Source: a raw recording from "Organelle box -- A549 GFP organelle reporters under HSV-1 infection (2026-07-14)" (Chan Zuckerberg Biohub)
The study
The archive films live A549 human lung adenocarcinoma cells, each well carrying one GFP-tagged organelle marker, either uninfected or given mCherry-tagged herpes simplex virus 1 (HSV-1) at MOI 3, on a spinning-disk confocal.

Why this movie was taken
It is one of 32 infected fields (wells C4, D4) for this marker, alongside 18 uninfected fields (A4, B4), collected as an organelle survey; nobody chose it for what it shows, and fields of one well may overlap. Four panels show one field. Top left: GFP-MAP1LC3B, a marker for autophagosomes, as a maximum projection that may not span the cells' whole depth. Top right: label-free phase, one plane. Bottom left: the virus's mCherry, which reports infected cells by filling them, one plane. Bottom right: Hoechst (DNA), one plane. There are 7 frames, at 0, 3, 6, 9, 12, 15 and 18 h after virus was added; 0.351 µm per pixel. Cells can move, divide or detach unseen between frames. Fluorescence is reduced in size, with gamma 0.7 and fixed contrast; the brightest parts can saturate. Bleaching, drift and focus are not corrected.

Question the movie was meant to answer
Do the MAP1LC3B signal, cell shape, nuclei and viral mCherry change over 18 h after virus is added, and if so when and in which cells?

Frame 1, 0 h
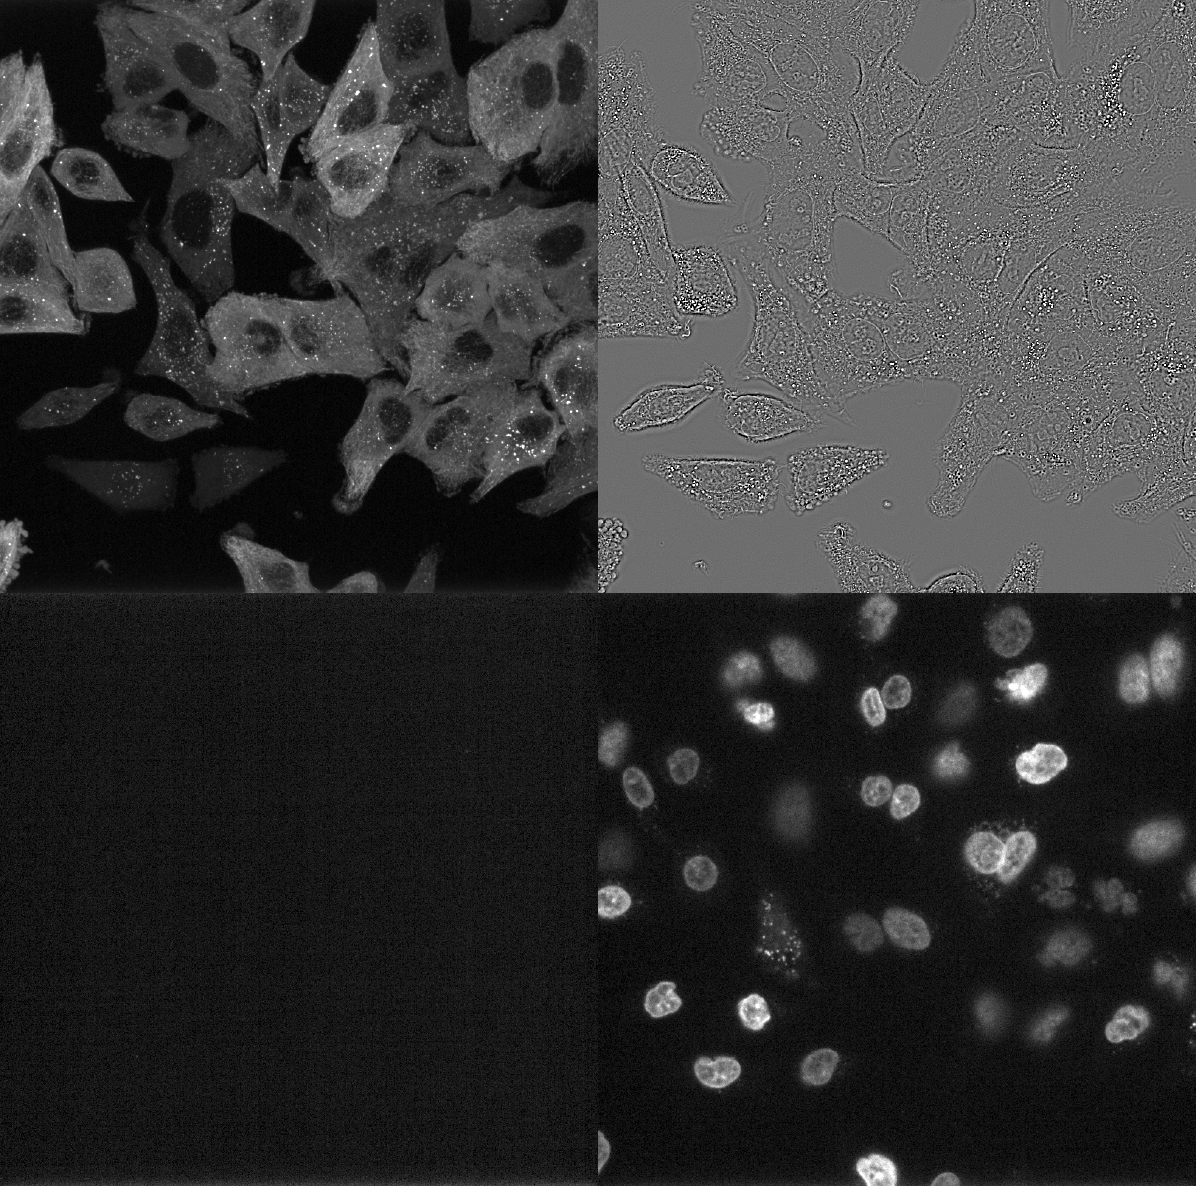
These A549 lung adenocarcinoma cells carry GFP-tagged LC3B, an autophagy protein that normally shuttles between a soluble cytosolic pool and a lipidated form anchored in autophagosome membranes. Autophagosomes enclose cytoplasm and fuse with lysosomes, so puncta count reflects both formation and clearance. HSV-1 enters by membrane fusion, sends its capsids to the nucleus, and expresses its genes there in a cascade. In other work its ICP34.5 protein binds Beclin 1 and restrains autophagy, so LC3B could move either way here. At MOI 3 most cells should receive virus, although not all will express it at the same time.

At 0 h the virus has yet to express: no cell shows mCherry above background. The cells are mostly spread and adherent, in a patchy island with loose spindle-shaped neighbours. LC3B is mainly diffuse in the cytoplasm and dimmer in many nuclei, with scattered puncta indicating basal autophagy; its level varies between cells, and one cell at the island's lower edge holds unusually large, bright puncta. Most nuclei are smooth ovals, but several are lobed or clustered, and one cell has Hoechst specks in its cytoplasm. These irregularities precede viral expression, so they probably reflect the cancer line, or staining stress, and should not later be credited to infection.

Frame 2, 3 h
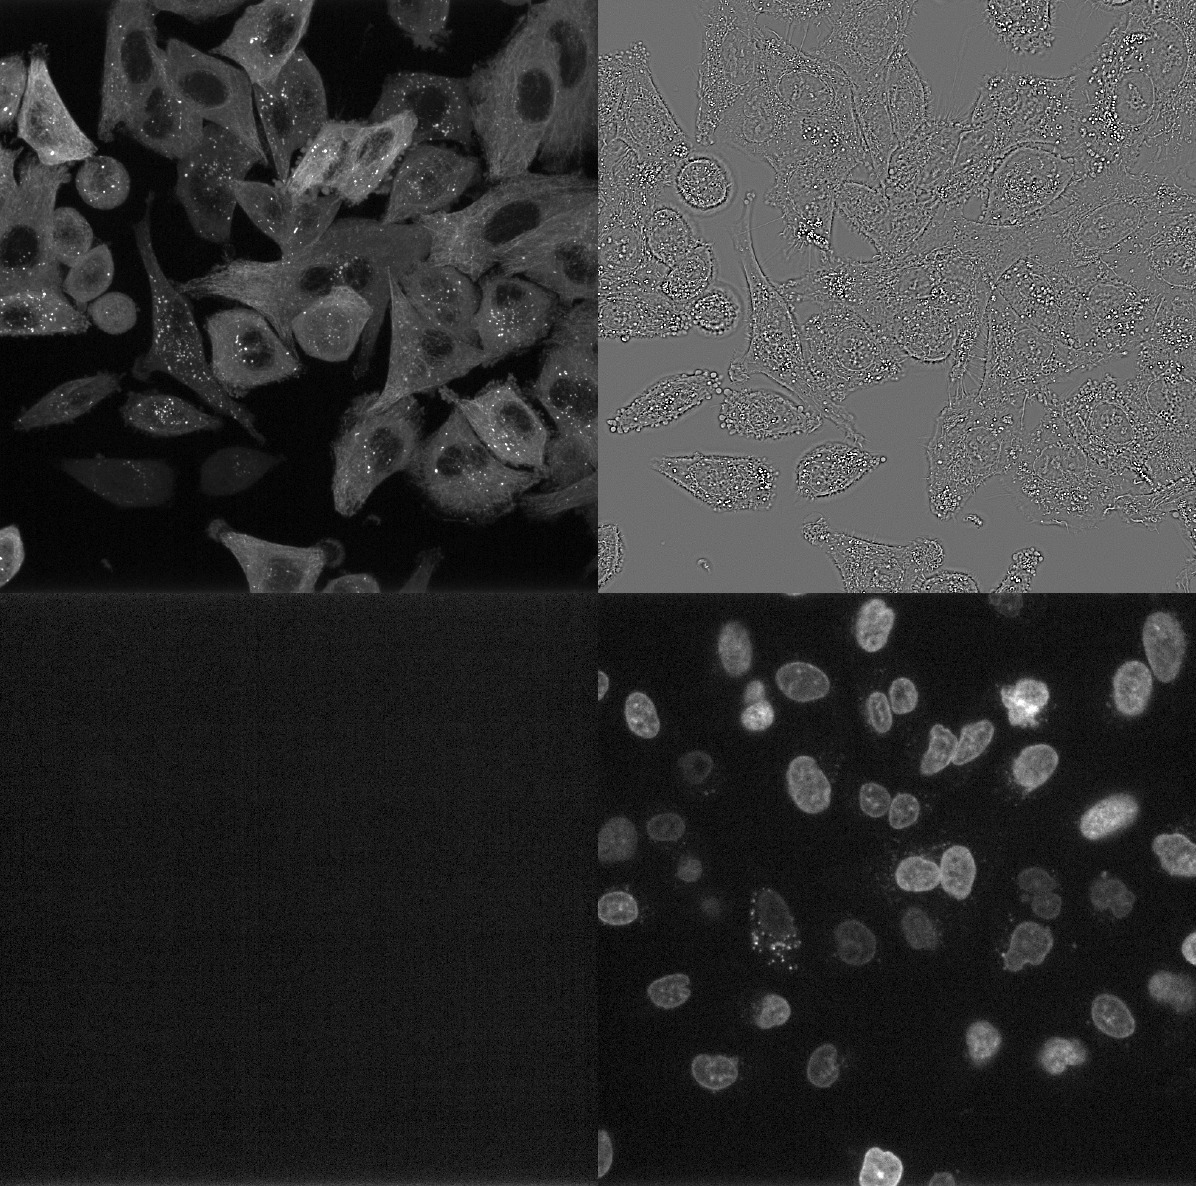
Viral expression is only just reaching the limit of detection. The previously spindle-shaped cell at the left edge, which has now rounded, carries a trace of mCherry barely above background; no other cell is convincingly positive. In other work HSV-1's immediate-early ICP4 already forms nuclear foci at 2 h (PMC6832731), so many more cells may be infected before enough mCherry has accumulated to see.

The cells are moving and changing shape, extending into gaps and drawing out long tails. Because the rounded left cell is also the first with reporter, early infection is a likely cause of its lost adhesion. Nearby, two small cells with small, dim nuclei now sit where one polygonal cell was; they could be daughters of an unseen division or a shrunken cell beside a newcomer.

LC3B remains mostly diffuse, with puncta clustered near the nucleus in several cells and no field-wide rise. The lower-island cell's large puncta are far less prominent, possibly through clearance or dispersal. Some cells show fibrous LC3B, perhaps reflecting its microtubule association. Lobed nuclei and cytoplasmic Hoechst specks persist; sharper nuclear outlines partly reflect focus.

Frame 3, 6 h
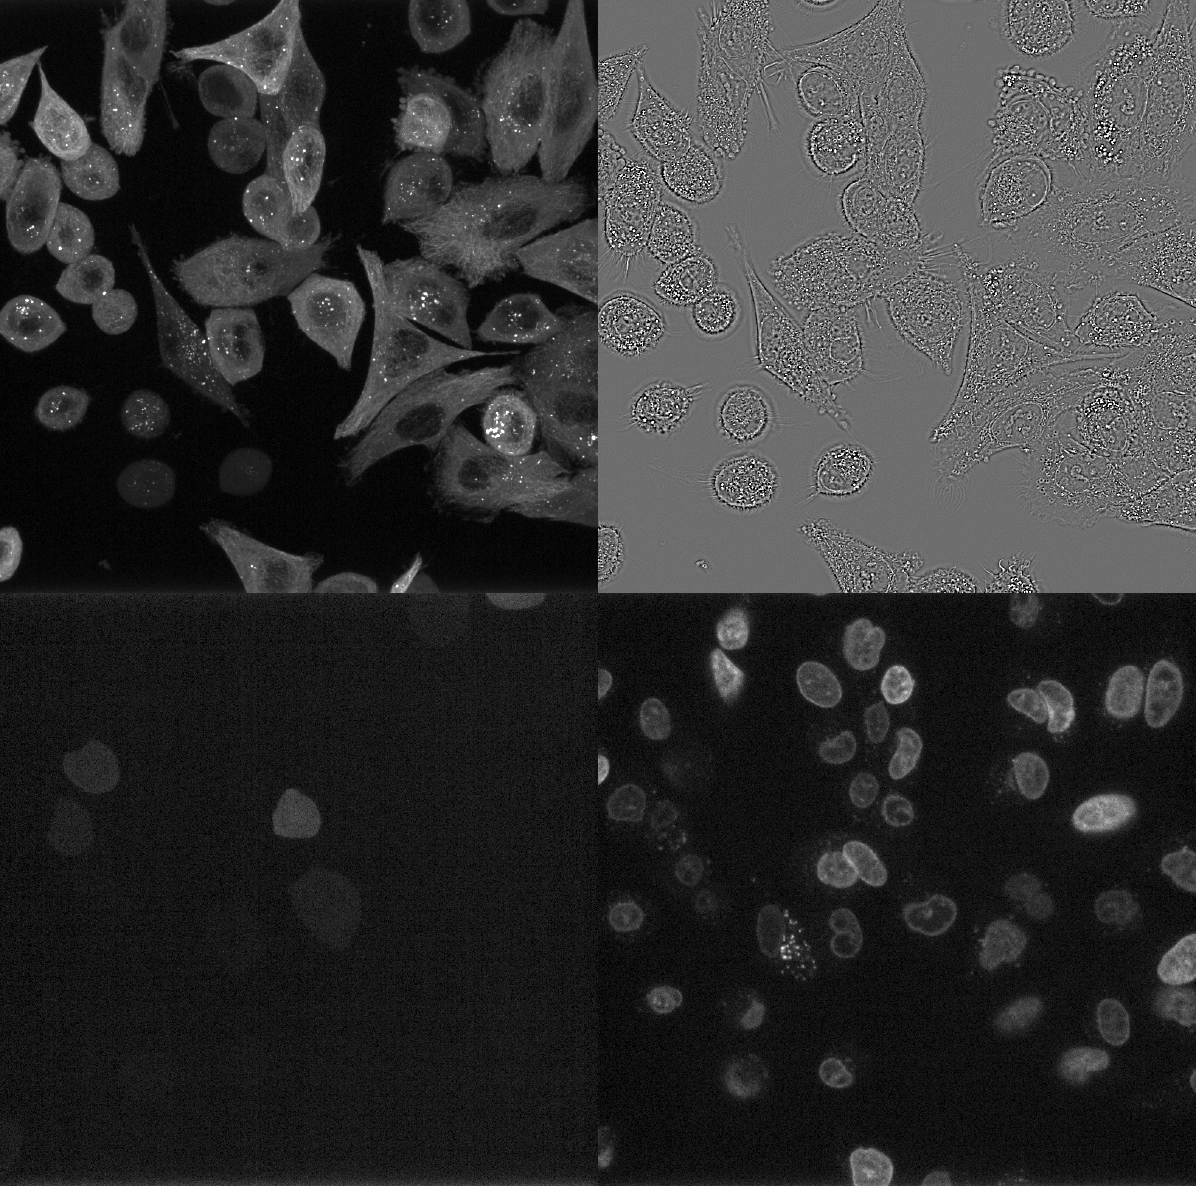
HSV-1 gene expression is now clear: mCherry fills about six cells, including two touching rounded cells at the left, one of them the cell that carried a trace at 3 h, one in the central cluster, a polygonal cell just below it and two at the top edge. A few more, among them the small cell beside the left spindle and a rounded lower-left cell, sit just above background. The uneven start probably reflects differences in virus dose and in how fast each cell expresses viral genes.

Adhesion is failing more widely than mCherry shows. The loose spindle cells have rounded, some leaving thin retraction fibres, and the island has opened gaps, so cells cover about 53% of the field, down from 66% at 0 h. Uninfected fields filmed the same way spread instead, so virus exposure is a likelier cause than imaging stress, and rounding may precede detectable reporter.

In the polygonal and central mCherry-positive cells, Hoechst now forms a rim around a darker interior. This fits viral replication compartments pushing chromatin outward, but some mCherry-negative nuclei look similar and focus contributes.

LC3B shows no shared response: mCherry-positive cells stay mostly diffuse with a few puncta, while the largest puncta fill a rounded, mCherry-negative cell in the lower island.

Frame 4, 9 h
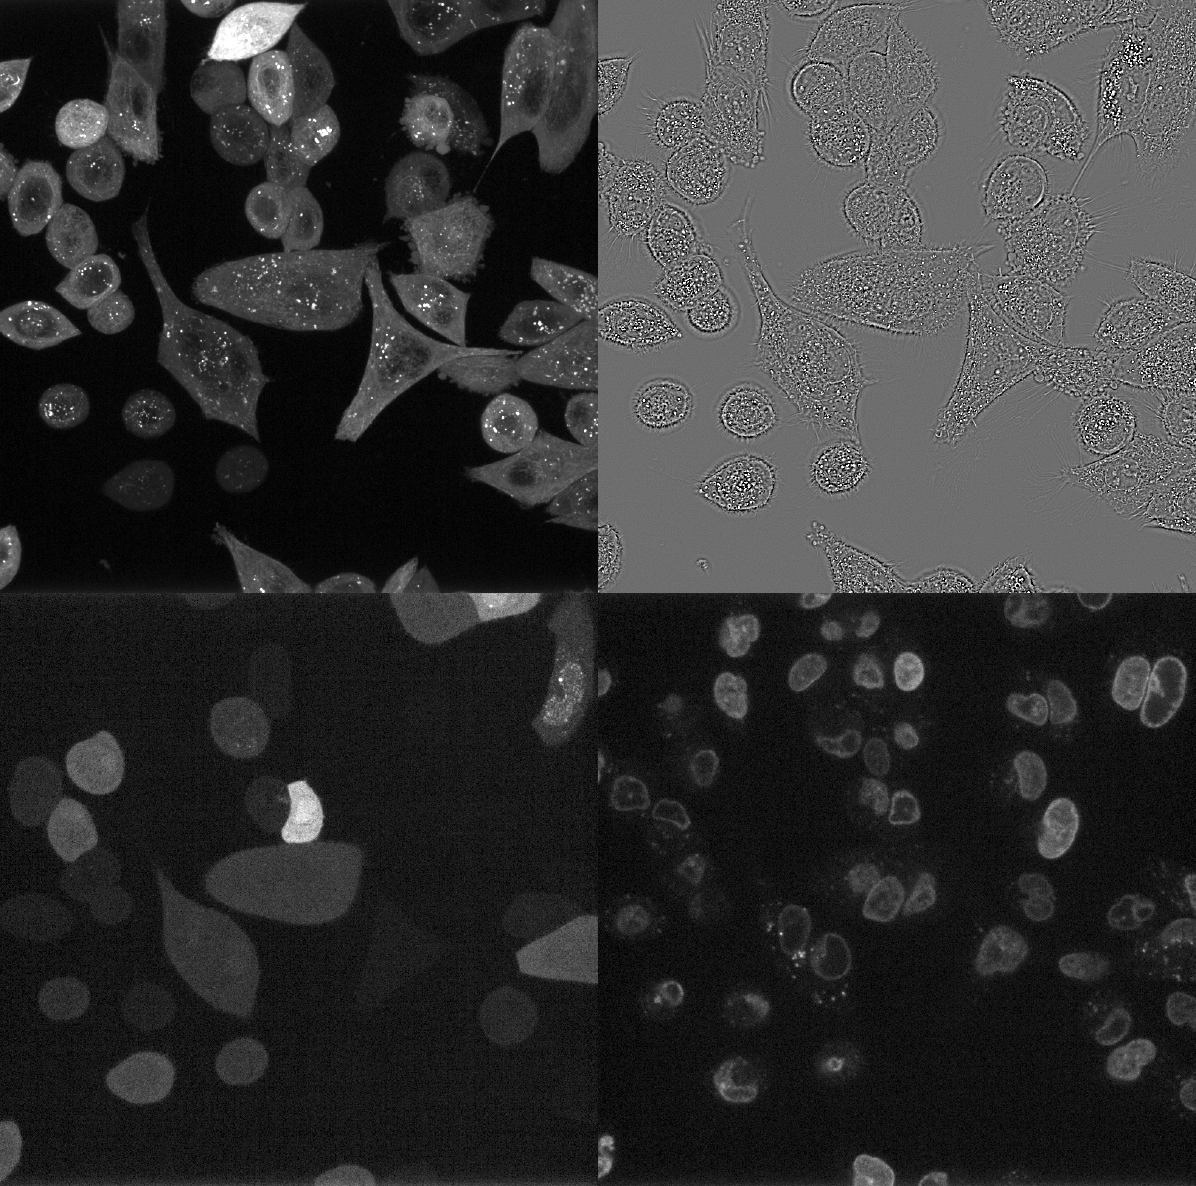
HSV-1 expression has spread to about half of the cells, and some infected cells appear to have fused. mCherry now fills over twenty cells at very different levels, brightest in the central-cluster cell that was among the leaders at 6 h. The broad cell below that cluster, which already had two nuclei, and its polygonal neighbour have become one smooth outline with even mCherry and apparently three nuclei. The left spindle and its small neighbour have likewise become one cell with two nuclei, LC3B brightness between those of the two partners, and Hoechst specks around both nuclei. Viral glycoproteins at the cell surface can drive such fusion, although overlap or unseen movement remains possible.

LC3B puncta are now numerous and scattered through both merged cells, and also increase in the faintly mCherry-positive triangular cell. Puncta density rises across the field too, but not in uninfected fields; retraction crowds puncta but need not explain all of it. More autophagosome formation, slower clearance or pooling of contents would fit. Two rounded mCherry-positive cells at lower left remain puncta-poor, so the response is uneven.

More infected nuclei show rim-like Hoechst, strengthening the replication-compartment reading. Island cells keep retracting, including some without clear mCherry.

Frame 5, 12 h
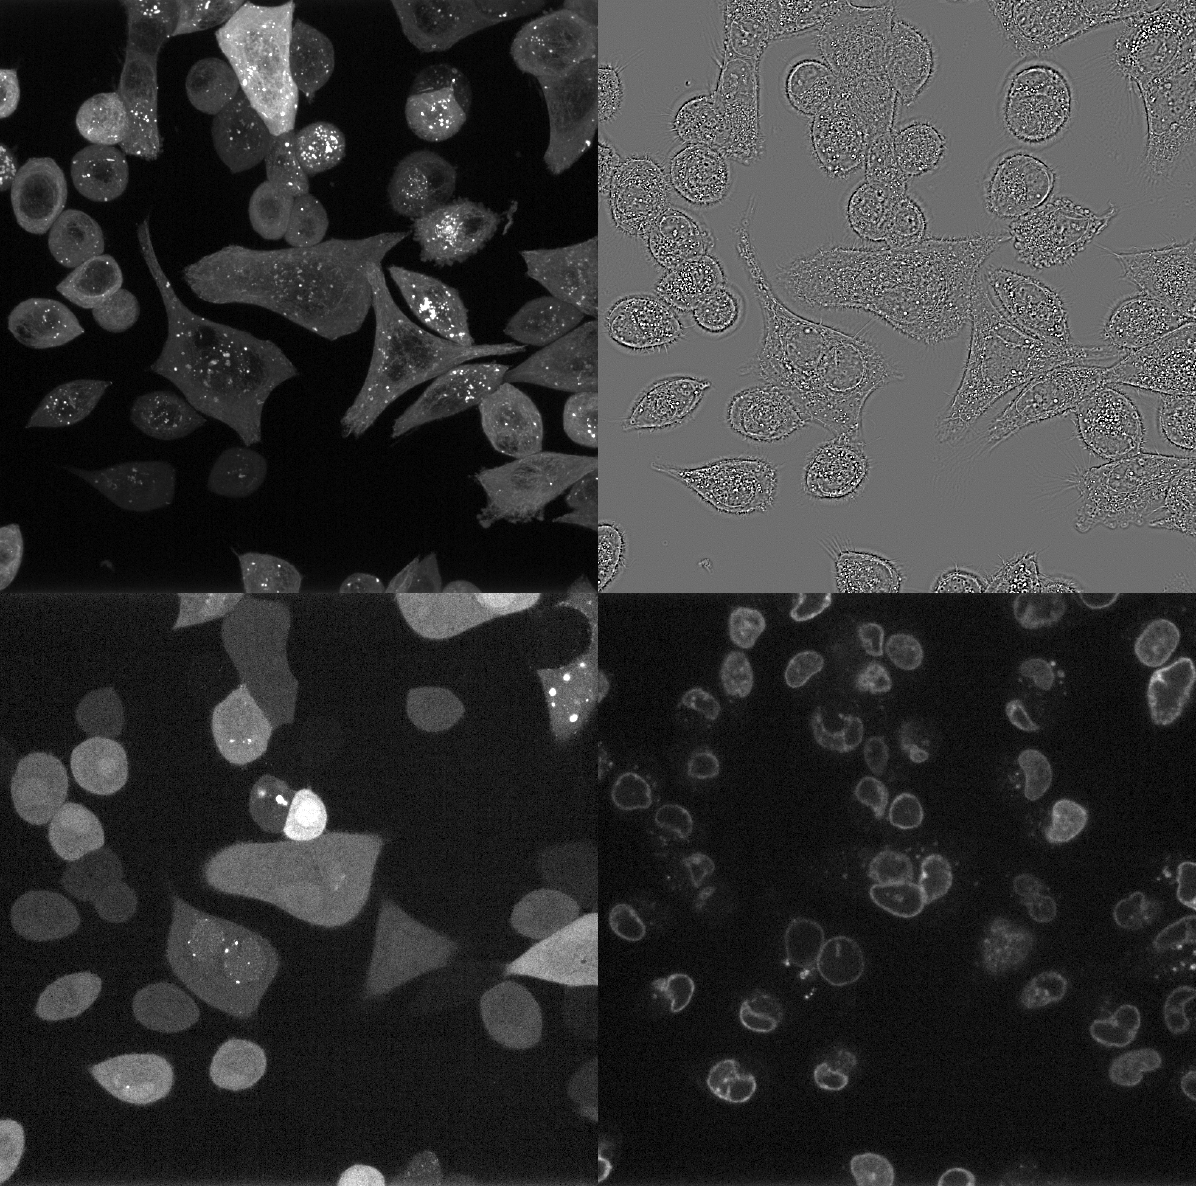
HSV-1 gene expression is still rising, and a third fusion has probably joined upper-cluster neighbours. At 9 h an exceptionally LC3B-bright, mCherry-negative cell lay against an oval, faintly mCherry-positive one; one tall cell now fills their place, with even mCherry, intermediate LC3B and at least two nuclei. Mixing of both contents fits fusion better than simple overlap.

mCherry brightens in nearly every positive cell and becomes clear in the triangular cell and a rounded upper-right cell. In several cells it is stronger over the nucleus. Compact mCherry bodies lie near the nuclei of the left merged cell and in the brightest cell's neighbour, while granules in the upper-right edge cell have become large globules; aggregates or reporter in degradative vesicles could explain them.

Thin Hoechst rims now mark about half of the measurable nuclei, against under a fifth at 9 h, as expected if replication compartments are enlarging. The broad merged cell's three nuclei cluster together.

LC3B diverges. The broad merged cell's puncta fall by about a third, the left one keeps nearly as many, gathered around its nuclei, and the densest puncta fill cells with little or no mCherry. Local viral restraint of autophagy, stress, an earlier infection stage or altered clearance could contribute.

Adhesion loss is not one-way: two rounded lower-left mCherry-positive cells have stretched out again.

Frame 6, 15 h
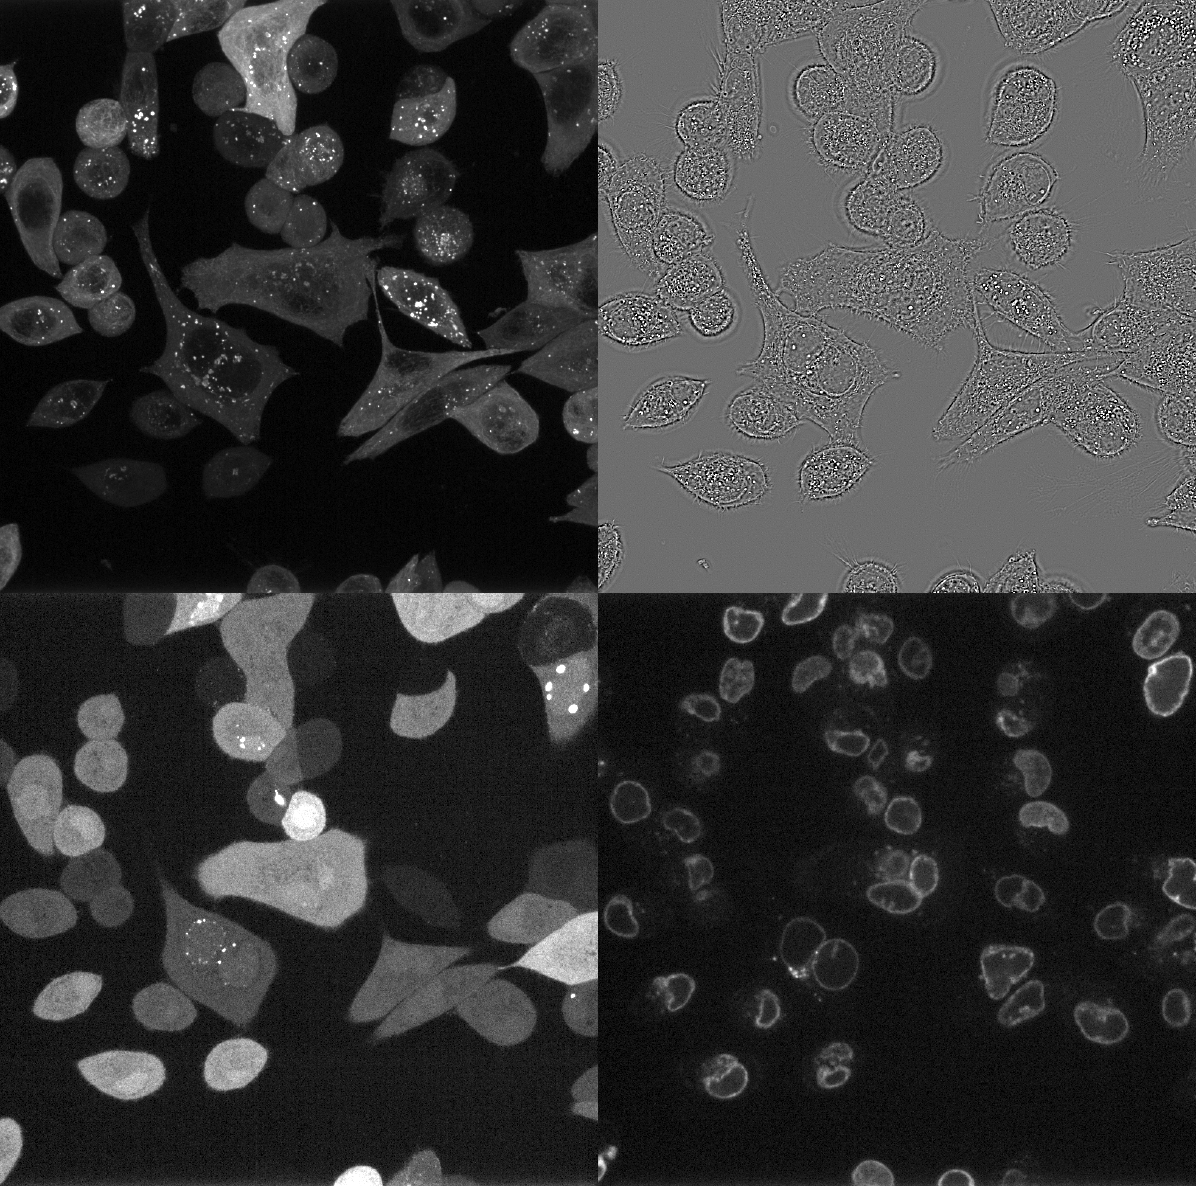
HSV-1 gene expression is reaching most of the remaining cells. mCherry rises in the triangular cell, becomes clear in its elongated neighbour and in a puncta-rich rounded central-cluster cell that was barely positive at 12 h, and appears faintly in the puncta-rich lower-island spindle. The nuclei of the triangular cell and its neighbour change from mottled to rimmed Hoechst as their mCherry rises, while two mCherry-negative cells at upper right keep filled nuclei. This supports replication compartments displacing chromatin, although focus may add to it. The tall upper cell now shows three nuclei, strengthening the fusion reading.

The newly positive cells show that dense LC3B puncta can precede detectable mCherry, favouring an early-stage response over complete escape from infection. The central-cluster cell's puncta become less intense, whereas the spindle's persist. The broad merged cell stays puncta-poor, but the left one gains perinuclear puncta and the tall one also gains, so any viral restraint is not uniform. The left cell's mCherry bodies surround one nucleus but do not, as a group, coincide with its LC3B puncta, so they are probably not simply autophagosomes.

One mCherry-negative upper-right cell rounds up, while a flat lower-right cell retracts or leaves.

